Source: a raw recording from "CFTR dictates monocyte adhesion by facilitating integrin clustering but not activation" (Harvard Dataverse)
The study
The authors ask how CFTR, the channel mutated in cystic fibrosis, bears on monocyte adhesion and on integrins. Flow-chamber recordings were made on three experiment days, with or without the chemokine CCL2 and with 0, 10 or 50 uM CFTR inhibitor.

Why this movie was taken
It is one of many short fields recorded so that monocyte behaviour under flow can be compared between conditions. Here CCL2 is present and cells were treated with 50 uM inhibitor (compound and timing not recorded); no addition during the movie is recorded. The paper describes a coating of P-selectin and ICAM-1. Monocyte source and shear stress are not recorded. 'Adherence' names the assay, not what each cell does. Single-panel transmitted light with DIC-like relief; nothing is fluorescent, so integrins cannot be seen. Dark bands at top or bottom appear to be channel walls. Flow runs right to left (inferred from motion). 512 x 512 px, about 0.97 um per pixel (inferred). All 30 raw frames, 0.1 s apart (rate inferred), 0 to 2.9 s; time since flow began is unknown, and cell density differs between fields.

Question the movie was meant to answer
How do monocytes in this field behave under flow with CCL2 and CFTR inhibitor: which move, how, and which stay in place?

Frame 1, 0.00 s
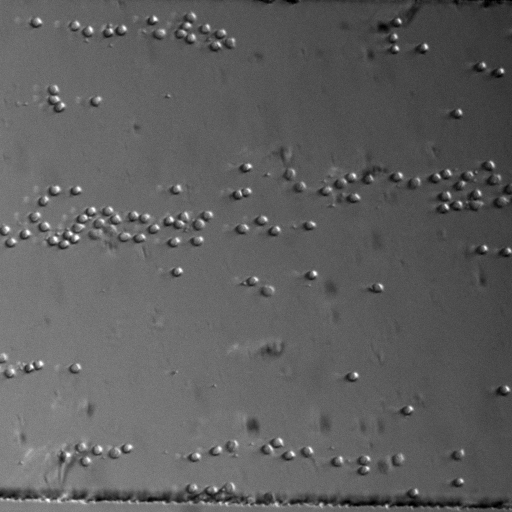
These monocytes sit in a flow chamber that stands in for an inflamed vessel wall, its floor reported to be coated with P-selectin and ICAM-1. In leukocytes generally, PSGL-1 forms short-lived bonds with P-selectin, so a cell pushed by flow rolls as bonds break behind it and form ahead. CCL2, acting through CCR2, signals inside the cell to extend and activate β2 integrins such as LFA-1, which then grip ICAM-1 and can turn rolling into arrest. The experiment asks whether blocking CFTR shifts that balance; integrin state itself is invisible here and must be inferred from how cells move.

At this moment roughly a hundred monocytes lie at or near the floor, many in streamwise bands and small clusters, with others alone on open substrate. Bands could arise because tethered cells disturb flow and help later ones land, or because the coating is patchy; a single frame cannot decide. Nearly all the cells are compact and round, about 10 to 12 µm across, with no obvious spreading or broad lamellipodia, so most have probably not progressed to firm spreading. Roundness fits rolling, recent arrest or loose settling equally well, so only displacement over the next frames can separate them.

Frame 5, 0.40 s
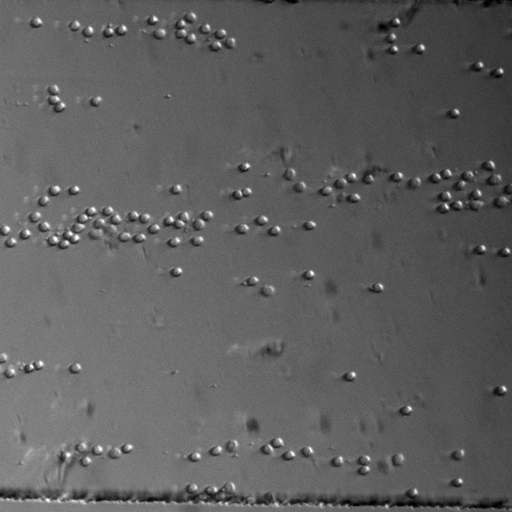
The monocytes now divide into two groups: a minority creep downstream while most hold their place against the flow. The movers are mainly isolated cells on open substrate; the fastest of these advance about 3 µm in 0.4 s, roughly 8 µm/s, and others about half that or less, while neighbours stay put, so this is not stage drift. Such slow, small-step progress is what rolling on brief PSGL-1–P-selectin bonds should give. A faint streamwise streak that crosses the floor below the upper-wall clusters at 0.30 and 0.40 s shows the contrast: probably an untethered monocyte carried at 3 mm/s or more, several hundred times faster, that passes without being captured. Rotation is not resolved.

Most cells in the bands show no measurable shift. Their hold could be LFA-1 on ICAM-1, dense selectin bonds or shelter from neighbours; 0.4 s cannot separate arrest from a pause. Crowding does not guarantee a hold: one monocyte in the cluster near the upper wall slipped about 5 µm past stationary neighbours, faster than any isolated roller, and a nearby trio creeps forward together by 1 to 2 µm.

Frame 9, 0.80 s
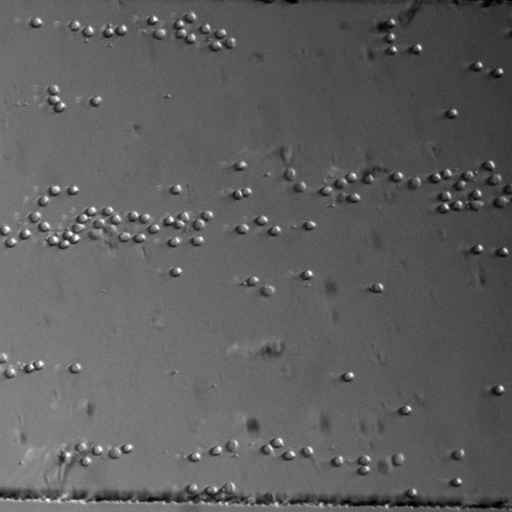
The same two groups persist: isolated monocytes keep rolling slowly downstream, while most cells in the bands have now held position for 0.8 s. Rollers differ in pace in a way that short-lived selectin bonds would probably produce. In the trio on the open floor toward the upper wall, the leading-row cell advances about 5 µm at a fairly steady, slowly rising pace, while its two companions move only about 1 µm, so they are not travelling as one unit. Another lone cell above the central band moves about 4 µm, two thirds of it in the second half of the interval, perhaps because a load-bearing tether broke. The cell that slipped past its neighbours earlier has slowed to between 1 and 2 µm.

One lone monocyte in open flow shows no measurable shift while others nearby advance 2 to 3 µm. Shelter from neighbours cannot explain its hold; LFA-1 gripping ICAM-1 could, despite the inhibitor, but so could locally dense P-selectin bonds. No cell visibly switches from a standstill to release.

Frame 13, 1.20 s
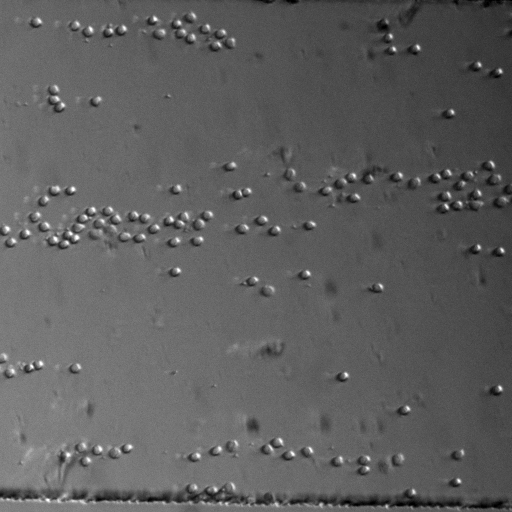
The contrast between rolling and held monocytes widens, and the fastest roller is now the lone cell above the central band. It travels about 10 µm in 0.4 s, against about 4 µm in the previous interval: 3.6 µm in the first 0.1 s, then 1.7 µm in each of the next two steps, then nearly 3 µm in the last. In neutrophils, breakage of a load-bearing tether makes rolling suddenly faster (PMC8230032), so a jump, a partial catch and a second jump are what a cell would do if its PSGL-1–P-selectin tethers were failing faster than new ones replaced them, though sparser P-selectin on that stretch of floor would also fit. It does not stop, so nothing here shows integrin arrest.

In the upper trio, the leading-row cell covers about 6 µm while its companions manage 2 µm or less. A lone cell in the lower open floor advances about 5 µm, nearly half of it in a single 0.1 s step; most other rollers move 1 to 3 µm.

Most band cells, and several isolated ones, have now held for 1.2 s. That makes a brief tether pause less likely for them, but does not prove LFA-1 binding.

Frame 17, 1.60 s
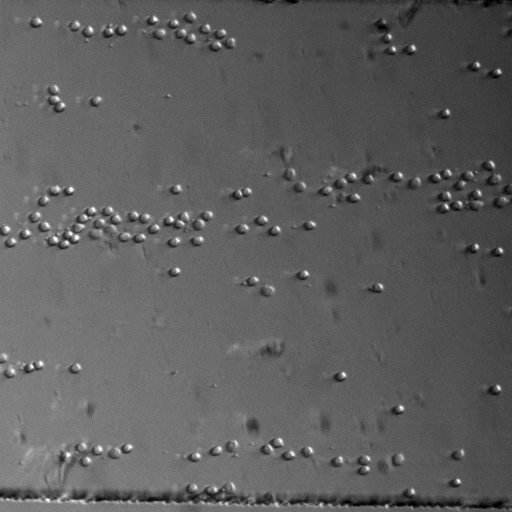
The lone monocyte above the central band, the fastest roller, has lost its hold on the floor. Present at 1.20 s, it is gone from its place at 1.30 s, when a faint streamwise streak runs from just downstream of its last position to the edge of the field, and it does not reappear. Its last PSGL-1–P-selectin tethers probably broke before LFA-1 could engage ICAM-1, though one loss cannot be blamed on the inhibitor. Crossing more than 200 µm within a single 0.1 s frame implies about 2 mm/s or more, which supports reading the slow movers as tethered. Any earlier recapture was only temporary.

A lone monocyte in the lower open floor advances about 6 µm and keeps gaining speed: about 1 µm in the first 0.2 s, then 1.6 µm, then nearly 4 µm in the last 0.1 s, as if load shifted to fewer tethers until one failed. Two other lone rollers, one just upstream of the upper trio and one above the upstream part of the central band, each move about 4.5 µm. In the cluster near the upper wall, one cell slips about 3 µm while its neighbours stay put. Most band cells have now held for 1.6 s.

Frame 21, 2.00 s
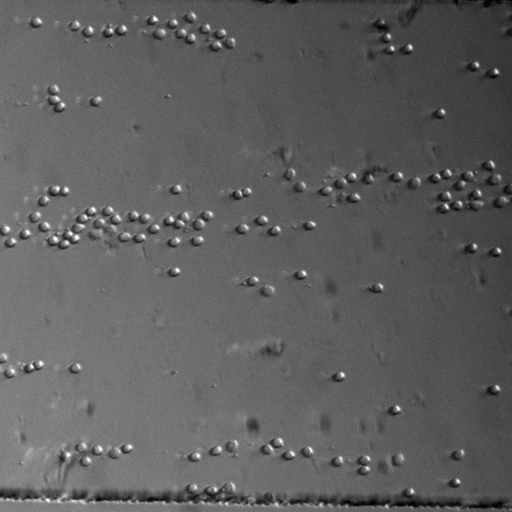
Rolling continues without a visible new loss or capture, and one monocyte rolls up against a held neighbour. At the downstream end of the central band, a cell advances 4 to 5 µm in small steps and closes the gap to roughly touching distance, while the neighbour it meets does not shift. Being in a band is therefore not the same as being arrested. Whether contact now slows this cell will test shelter against its own bonds.

At 1.70 s a streak about 315 µm long crosses the lowest group of held cells, probably an untethered monocyte swept past at about 3 mm/s. It is not captured, so neither the coating nor the held cells beneath it stop every cell that flows by; its height above the floor is unknown.

The isolated monocyte upstream, above the central band, moves about 5 µm, more in the first half than the second. That slowing suits a fresh load-bearing PSGL-1–P-selectin tether, and since it does not stop, it is not evidence of LFA-1 arrest. A cell in the small group near the upper wall and the recent jumper on the lower open floor each gain about 3 µm; most other rollers move 1 to 3 µm.

Most band cells and several isolated ones have now held for 2.0 s and remain round, so firm attachment without spreading is plausible, but its molecular basis remains unseen.

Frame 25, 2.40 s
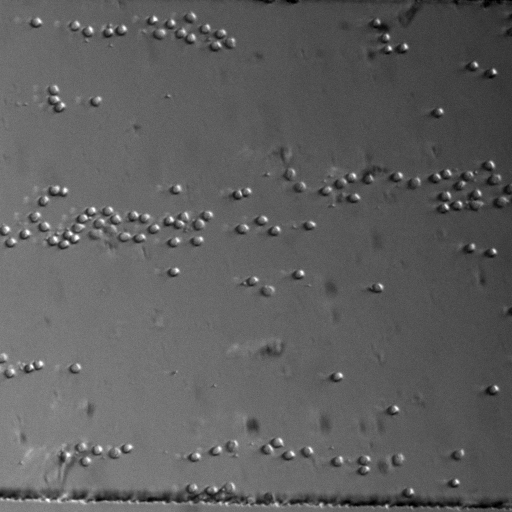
The monocyte that rolled up against its held neighbour at the downstream end of the central band has nearly stopped, gaining 1 µm or less after about 4 µm before, and the neighbour still does not yield. This is what mechanical blocking or shelter by an anchored cell would produce, although new LFA-1–ICAM-1 or selectin bonds would look the same. A slow cell inside a band therefore need not be integrin-arrested.

Rolling elsewhere stays uneven, with no visible loss. In a pair on the open floor near the upstream edge, the rear cell covers about 4 to 5 µm, mostly in the second half, while the front one moves about 2 µm, so the gap narrows. Two cells in the small upstream group near the upper wall gain about 4 µm each, their partners about 2 µm. The earlier lower-floor jumper now makes small, even steps totalling about 2 µm.

A lone cell on open floor still holds at 2.4 s, as do most band cells, so sustained attachment under inhibitor does not require neighbours.

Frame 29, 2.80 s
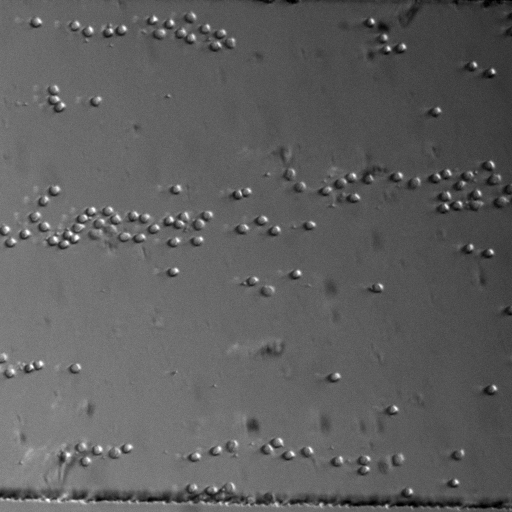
A second monocyte has lost its hold: the cell that had rolled up against its held neighbour at the downstream end of the central band. It is intact at 2.40 s, caught in the act of leaving at 2.50 s as a half-strength image in its old place with a streamwise streak beyond, and gone by 2.60 s, while the neighbour stays put. Flow carried it off past the neighbour's flank, probably when its last tethers broke; reaching the edge of the field in what remained of that frame takes about 1 mm/s or more. Neither the contact nor any new LFA-1–ICAM-1 bonds suggested at 2.40 s held it for long, so its near-stop was a pause, not stable arrest.

Other rollers remain tethered. The most wall-ward cell in the small upstream group near the upper wall gains 5 to 6 µm, more than half in the last 0.1 s, its partners 1 to 2 µm; the rear cell of the open-floor pair slows to about 3 µm. Most band cells and a lone open-floor cell have now held for 2.8 s. Firm attachment thus persists under inhibitor, but its integrin dependence, and any CFTR effect, require comparison fields.

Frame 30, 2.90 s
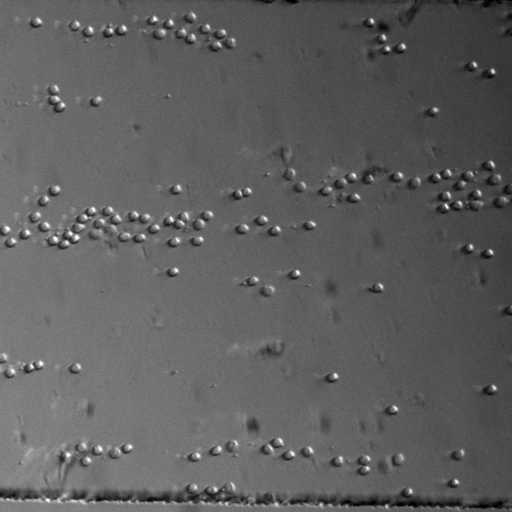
Over this last 0.1 s rolling continues in small, unequal steps, and no monocyte is visibly lost, captured or newly arrested. The isolated cell upstream, above the central band, advances about 3 µm and a lone cell on the lower open floor about 2 µm, momentary speeds of 20 to 30 µm/s that PSGL-1–P-selectin bonds breaking and re-forming could produce. One cell of the small upstream group near the upper wall gains 1 to 2 µm, and most other rollers 1 µm or less, near the limit of what one frame step can resolve.

Most band cells and some isolated ones have held, still round, for the whole 2.9 s. In this field, then, a stationary majority coexists with a slowly rolling minority, two of which detached. Stable attachment survives the inhibitor, but whether LFA-1 on ICAM-1 or dense selectin bonds provide it is unseen, and whether inhibition makes holding rarer needs the comparison fields.

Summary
In a flow chamber reported to present P-selectin and ICAM-1, monocytes can roll on PSGL-1–P-selectin bonds. In other work, CCL2 activates integrins such as LFA-1, whose grip on ICAM-1 converts rolling to arrest; monocytes lacking CFTR are reported to activate integrins normally but cluster them poorly, and so adhere less (PMC13685610).

From 0 to 2.9 s, most of the roughly 120 monocytes held position, chiefly in bands and clusters, while about twenty crept downstream. Rollers followed throughout averaged roughly 1.5 to 9 µm/s, in uneven steps that suggest tethers failing and re-forming. The upper trio spread apart: its leading-row cell covered about 26 µm, its companions about 10 µm. Two faint streaks, at 0.3 to 0.4 s and 1.6 to 1.8 s, are probably untethered cells passing at 3 mm/s or more; neither was captured.

One lone roller sped up after 0.8 s and was gone by 1.3 s. Another rolled up to a held neighbour by 2.0 s, nearly stopped by 2.4 s, was leaving at 2.5 s and gone by 2.6 s. Each left a streak downstream, so both detached into flow. A few monocytes also crept in over the upstream edge during the movie, the clearest from about 1.4 s. No roller clearly became stably arrested, and no held cell clearly let go.

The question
Partly answered. Comparing 0.00, 0.80, 1.60, 2.40 and 2.90 s shows which cells move: mainly isolated or loosely grouped monocytes on open floor roll slowly and irregularly, and one cell slips out of a crowded cluster near the upper wall. Most band cells, plus a few isolated ones, stay put. The 1.30 and 2.50 s frames show the two losses. Stationary attachment is therefore compatible with CCL2 plus 50 µM inhibitor.

Other fields give context. About 15% of cells here moved more than 2.5 µm in 2.9 s, against about 28% and 63% in two other treated CCL2 fields, about 10% in one CCL2 field without inhibitor, and about 86% in one field with neither. That fits CCL2 promoting a hold and, less surely, the inhibitor weakening it; this field lies nearer the untreated CCL2 field than its treated companions. Single fields, differing density and unknown time since flow began prevent a verdict, and the movie cannot show whether integrins or selectins hold the cells.

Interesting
Rollers are commoner in the upstream half, whereas the downstream half is almost entirely held. Cells may roll some distance before arresting, or the coating may vary. The pattern is fairly clear, its cause unknown; imaging the coating and tracking cells from landing would test it.

Many held cells look flatter and paler, while rollers show somewhat stronger relief, by about a tenth. Held cells may have begun to flatten slightly onto the floor, although focal height and uneven illumination could mimic this. Confidence is low; interference reflection microscopy would measure contact area.

Both losses came from rollers, one after a speed-up and one after a near-stop beside an anchored cell. Slowing may therefore be a poor predictor of arrest, and contact may block a cell, or expose it to disturbed flow, without stabilising it. Two events make this tentative; many longer tracks, with LFA-1 or P-selectin blockade and an activated-integrin reporter, would show which pauses become arrest.

